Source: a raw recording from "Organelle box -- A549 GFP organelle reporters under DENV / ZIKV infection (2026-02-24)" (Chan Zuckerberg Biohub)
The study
Live A549 human lung adenocarcinoma cells, each well carrying one GFP-tagged organelle marker, were imaged in 3D every 6 h on a spinning-disk confocal in two uninfected wells, a dengue-infected well and a Zika-infected well. The collection lets organelles be compared with and without infection.

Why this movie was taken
It is one uninfected control field, from well A3; 17 fields from two wells are uninfected controls for this marker. No virus was added here. Left: GFP-tagged VPS35, marking retromer/endosomes, as a maximum projection that may not span the whole cell depth. Right: label-free phase, one plane, reconstructed from brightfield. There are no nuclear, membrane or infection markers. Four frames, at 0, 6, 12 and 18 h after the first; filming began a few hours after virus was added to the infected wells. Scale 0.352 µm per pixel. Fluorescence is reduced in size, with fixed contrast and gamma 0.7; the brightest parts can saturate. Bleaching, drift and focus are uncorrected. Cells can move, divide or detach unseen between frames. The field was not chosen for what it shows.

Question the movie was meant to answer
How do the VPS35 signal and the cells' number, shape and position compare across 18 h without infection?

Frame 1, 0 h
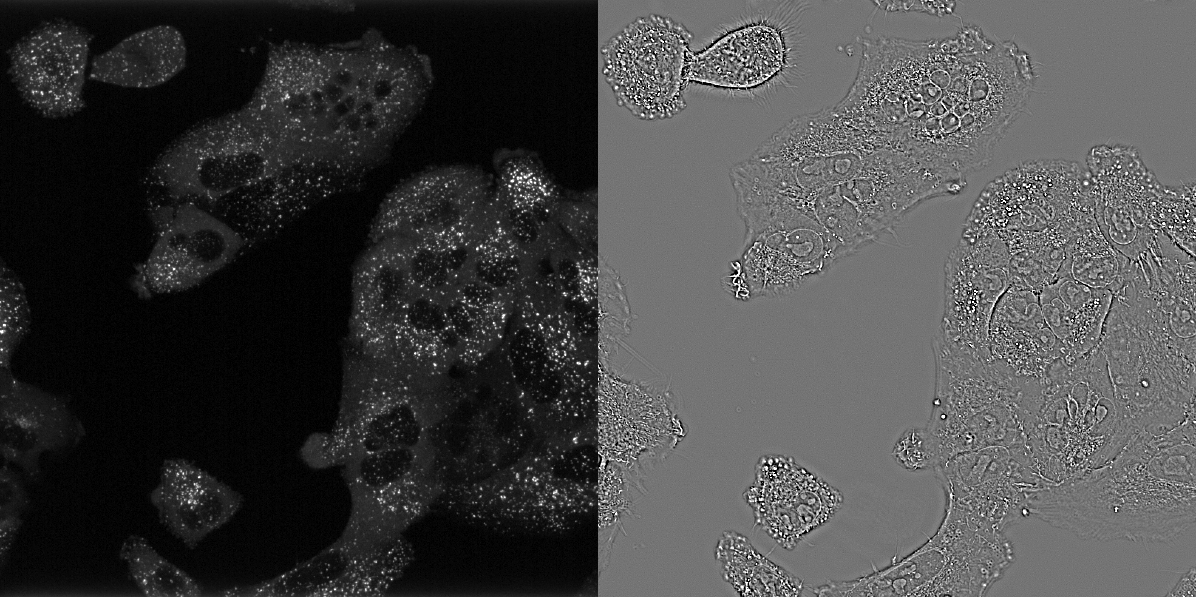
Retromer is working in what look like healthy, spread A549 epithelial cells. VPS35 is the scaffold of its VPS26-VPS29-VPS35 core, which Rab7a and SNX3 recruit onto endosomes (PMC6031384). There it helps send membrane proteins back to the Golgi or the surface, sparing them from lysosomes; its long-assumed part in retrieving the mannose-6-phosphate receptor is now debated (PMC5814863). GFP-VPS35 therefore shows both pools: puncta for the membrane-bound coat, and a diffuse haze for the cytosolic reserve. Nuclei exclude the haze, and the few puncta over them probably lie above or below in the projection.

The cells form a large cohesive island, a smaller group and a few loners, with about half the field left as open substrate. Endosomes scatter widely through flat cells but gather beside the nucleus in compact ones, as expected if dynein draws them toward the microtubule-organizing centre. Haze and puncta differ between neighbours, so expression or endosome load varies. The smaller group holds a cluster of a dozen or so round, VPS35-excluding compartments; several already contain nucleolus-like bodies, so a fragmented nucleus, or two in adjoining cells, is likelier than vacuoles. A pear-shaped cell has pulled in its margin and left retraction fibres. It lacks a clear nuclear void, so it may be rounding for mitosis, although a thick, partly detached interphase cell could look alike (PMC10165398). The large island's edge bears a puncta-poor protrusion.

With no virus here, the series tests how much endosomes and cells change through ordinary growth and migration.

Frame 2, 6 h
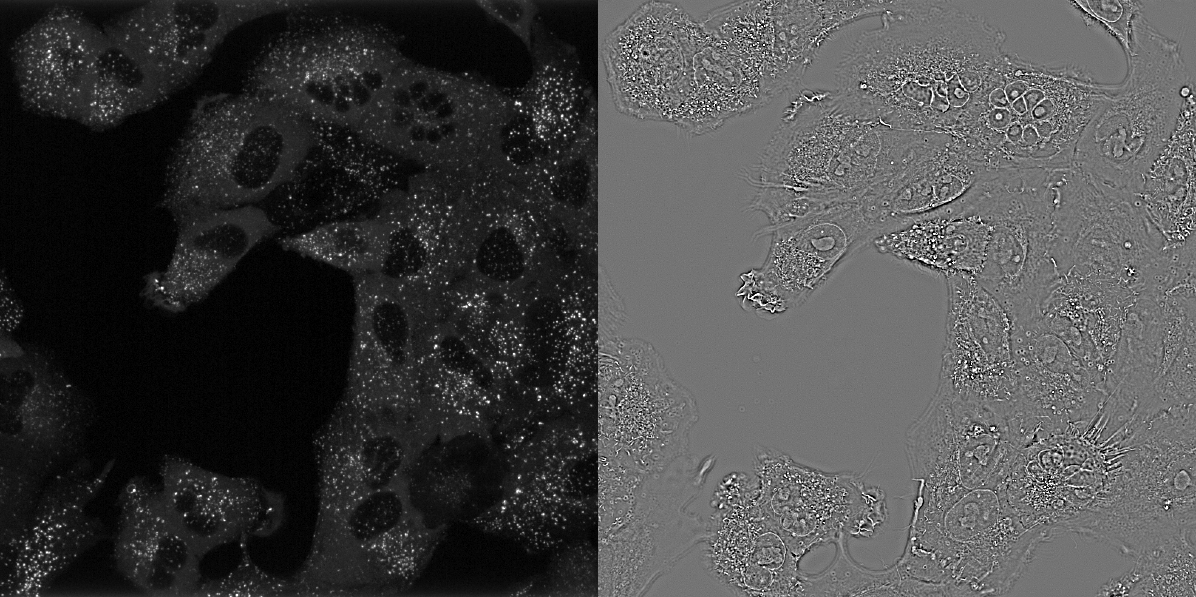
The epithelial cells are spreading and joining: the large island and the smaller group, separated by bare substrate at 0 h, now meet, and covered area rises from about half to about two-thirds of the field. A broad central gap remains. This probably combines lamellipodial crawling with new cell-cell adhesion, although six-hour gaps hide the contacts forming. The pear-shaped cell's place is now taken by flat cells pressed together, so its retraction was temporary if one of them is that cell; completed division or a newcomer could also explain this. The lower loners also appear to have joined and touch the island through thin, concave bridges.

The island's compact dome has flattened. Its VPS35 puncta are about 12% sparser per area and its haze falls too, while puncta keep the same share of the signal, about 11%. Spreading and thinning would do this without retromer leaving its membranes.

The upper group's ruffled tip holds bright VPS35 clumps at its base, and a lower cell shows a VPS35-rimmed ring about 3 µm wide beside a textured margin. Ruffles can fold into macropinosomes (PMC2966440), so retromer may be coating such large endosomes here.

The round compartments now form two clusters with nucleolus-like bodies, further favouring fragmented nuclei. Either an unseen abnormal division separated them, two adjoining cells moved apart, or they spread within one cell; no clear border decides it.

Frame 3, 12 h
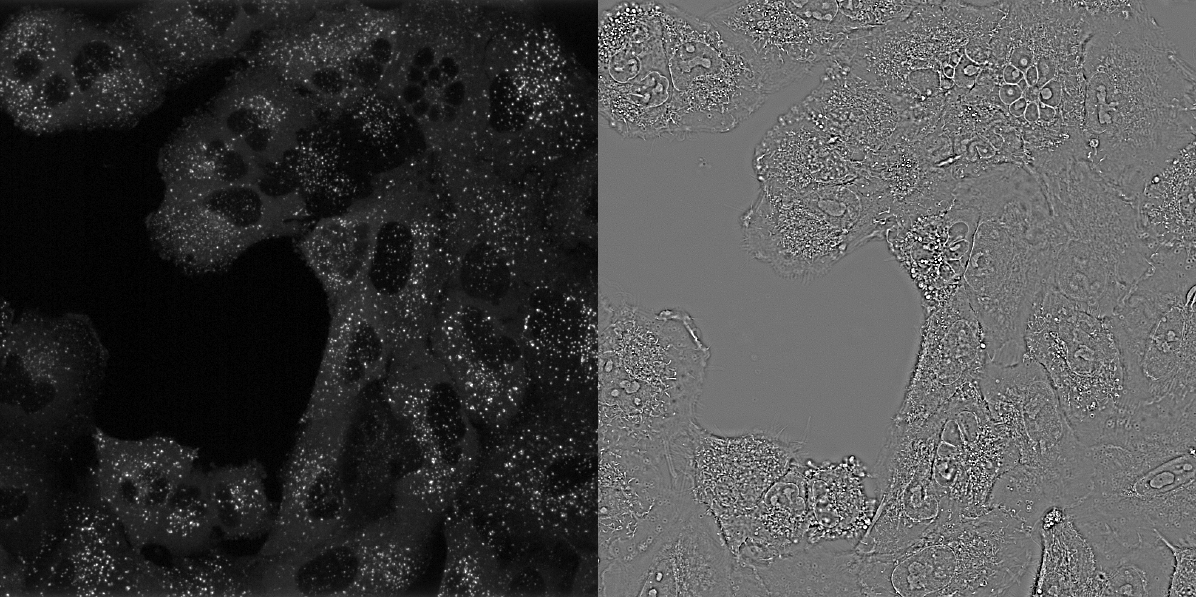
The sheet keeps closing over bare substrate, but its cells take turns advancing and pulling back. The left-hand cell pushes a broad, puncta-poor margin into the gap and ends in a phase-dense fold, probably an actin-rich ruffle. The lower group now lies against the left-hand cells, and wider cell contact has largely replaced its thin bridges to the island. Meanwhile, the ruffled tip reaching from the upper cells has been replaced by a smooth, rounded lobe set farther back, so that protrusion was not sustained.

Extra nucleus-shaped voids in the upper-left and lower groups could reflect division, but flattening or cells arriving would also expose them.

VPS35 still forms many puncta over a cytosolic haze, so retromer recruitment seems to persist as cells change shape. The lower cells keep coarse puncta near their nuclei, while the advancing margin has few.

The petal-like cluster of round compartments persists in a still-spread cell. This favours a long-lived, abnormally divided nucleus over apoptosis, which usually finishes within hours.

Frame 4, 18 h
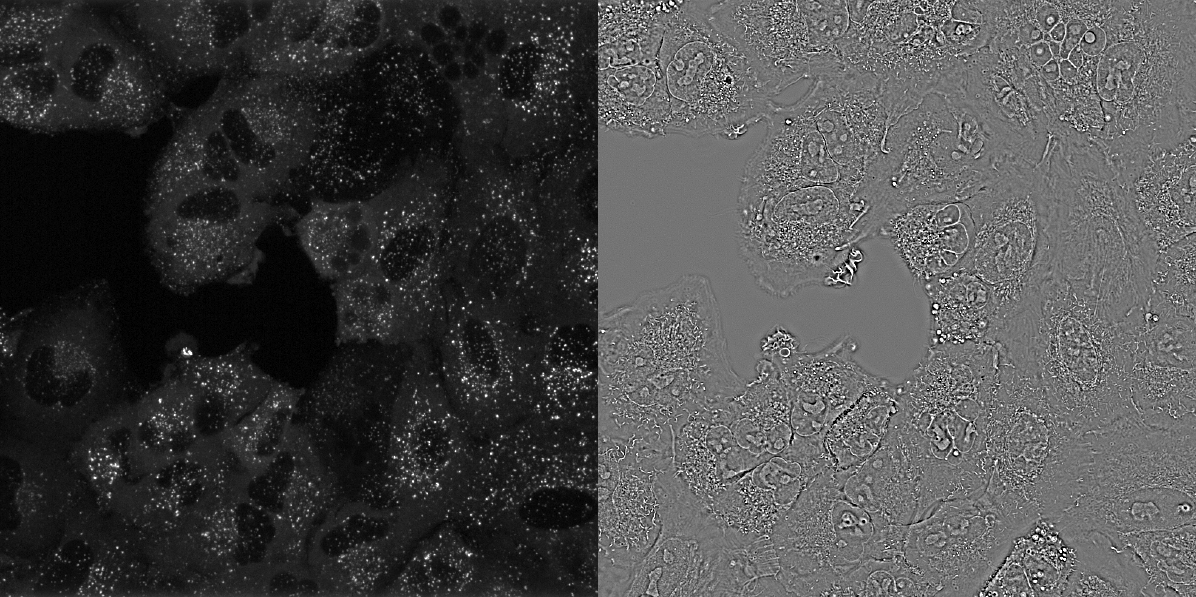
The sheet is closing the gap from several sides, and cells now cover more than four-fifths of the field. The lower group has moved well into the bare substrate and joins the right-hand cells, sealing the cleft between them. The left-hand cell has replaced its folded edge with a broad, smooth margin, probably a lamellipodium, while its endosomes gather in the hollow of a crescent-shaped nucleus, a likely microtubule-organizing centre. The upper lobe has advanced slightly and ruffles again at one side, and cells link it to the upper-left group around a small hole.

Neighbours also rearrange: the long, brighter cell lining the gap no longer spans that edge, and the dim cell that lay behind it now reaches it. The lower group shows more nuclei, from division, cells moving up, or both.

VPS35 keeps its puncta and haze with no large field-wide shift since 12 h, so endosomal retromer appears stable through crowding and migration. A saturated VPS35 clump sits on a ring-like vesicle, about 2 to 3 µm wide, at the base of a wrinkled, faintly hazy protrusion on the lower group. This resembles the earlier ruffled tip, so a ruffle feeding a macropinosome is plausible; a dying fragment or autofluorescence is not excluded.

The petal cluster has loosened in a dim, spread cell. The second cluster lies across a clear border in a cell with brighter haze, so the two now belong to different cells, each apparently with a long-lived, fragmented nucleus.

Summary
Retromer cycles between a cytosolic pool and endosomes, where VPS35 helps sort cargo away from lysosomes. Here both pools persist in A549 cells, as haze and puncta, while the cells spread and join: those with detectable haze cover about 48, 65, 76 and 84% of the field at 0, 6, 12 and 18 h. At 0 h, a large island, a smaller group and a few loners are separated by bare substrate. By 6 h the island and smaller group have met, the island has flattened and its puncta are sparser. By 12 h the left-hand and lower cells have joined along wider contacts, while one ruffled protrusion has given way to a smooth lobe. By 18 h the lower group has moved into the gap and sealed its cleft with the right-hand cells, leaving a smaller opening. Crawling with lamellipodia and new adhesions probably drives this closure, with cell division or arrivals possibly contributing. Endosomes mostly keep to cell bodies and perinuclear regions. Smooth advancing margins hold few, but ruffled tips can carry bright VPS35 clumps.

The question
Largely answered for this field, except cell number. Position and shape change clearly: compare the separate groups at 0 h with the joined island at 6 h and the narrowed gap at 12 and 18 h. More nuclei appear later, suggesting more cells in view, but no mitosis is unambiguous and cells cross the field edges, so division cannot be separated from arrival. VPS35 keeps its pattern: typical haze is level, detected puncta fall from about 98 to 86 per 1000 µm² of cell, most of it by 6 h, and puncta hold about 10-11% of the signal. Puncta stay equally sharp, arguing against a large focus change, so spreading is the likeliest cause of the thinning. Two other uninfected fields, one from each well, behave alike, with cover rising from about 55 to 93-94% and puncta density falling 7-11%. These are display-scaled projections, so total VPS35 per cell is not measured, and three control fields cannot define normal variation or reveal infection effects.

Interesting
1. Clusters of round, VPS35-excluding compartments persist through 18 h: one group at 0 h, two at 6 h, and two different cells by 18 h. A gap-edge cell shows similar ones at 12 and 18 h. Nucleolus-like bodies, present from 0 h, suggest fragmented nuclei after abnormal division. Fairly sure they are nuclear; whether one cell divided or two already adjoined is open. Test with DNA and lamin labels and histone time-lapse.

2. A cell in the upper group appears to combine little haze with many puncta from 0 to 18 h: its haze is roughly a fifth of its neighbours', yet puncta density is comparable and puncta hold about twice the share of signal. It might express less tagged VPS35, keep a larger membrane-bound fraction, or simply be thin. The contrast is clear, but its identity across gaps and its cause are uncertain. Test by tracking every few minutes, volumetric quantification and staining for total VPS35 and VPS26.

3. Broad, smooth margins hold few puncta: in the left-hand cell at 12 h, about 37 per 1000 µm² against 117 in the cell body. Ruffled tips differ, with VPS35 clumps at 6 h and a bright clump on a ring-like vesicle at 18 h. Thin lamellipodia may exclude endosomes, while ruffles may form macropinosomes that recruit retromer. Moderately sure of the pattern, less of the mechanism. Test with actin and dextran uptake, fast 3D imaging and Arp2/3 inhibition.

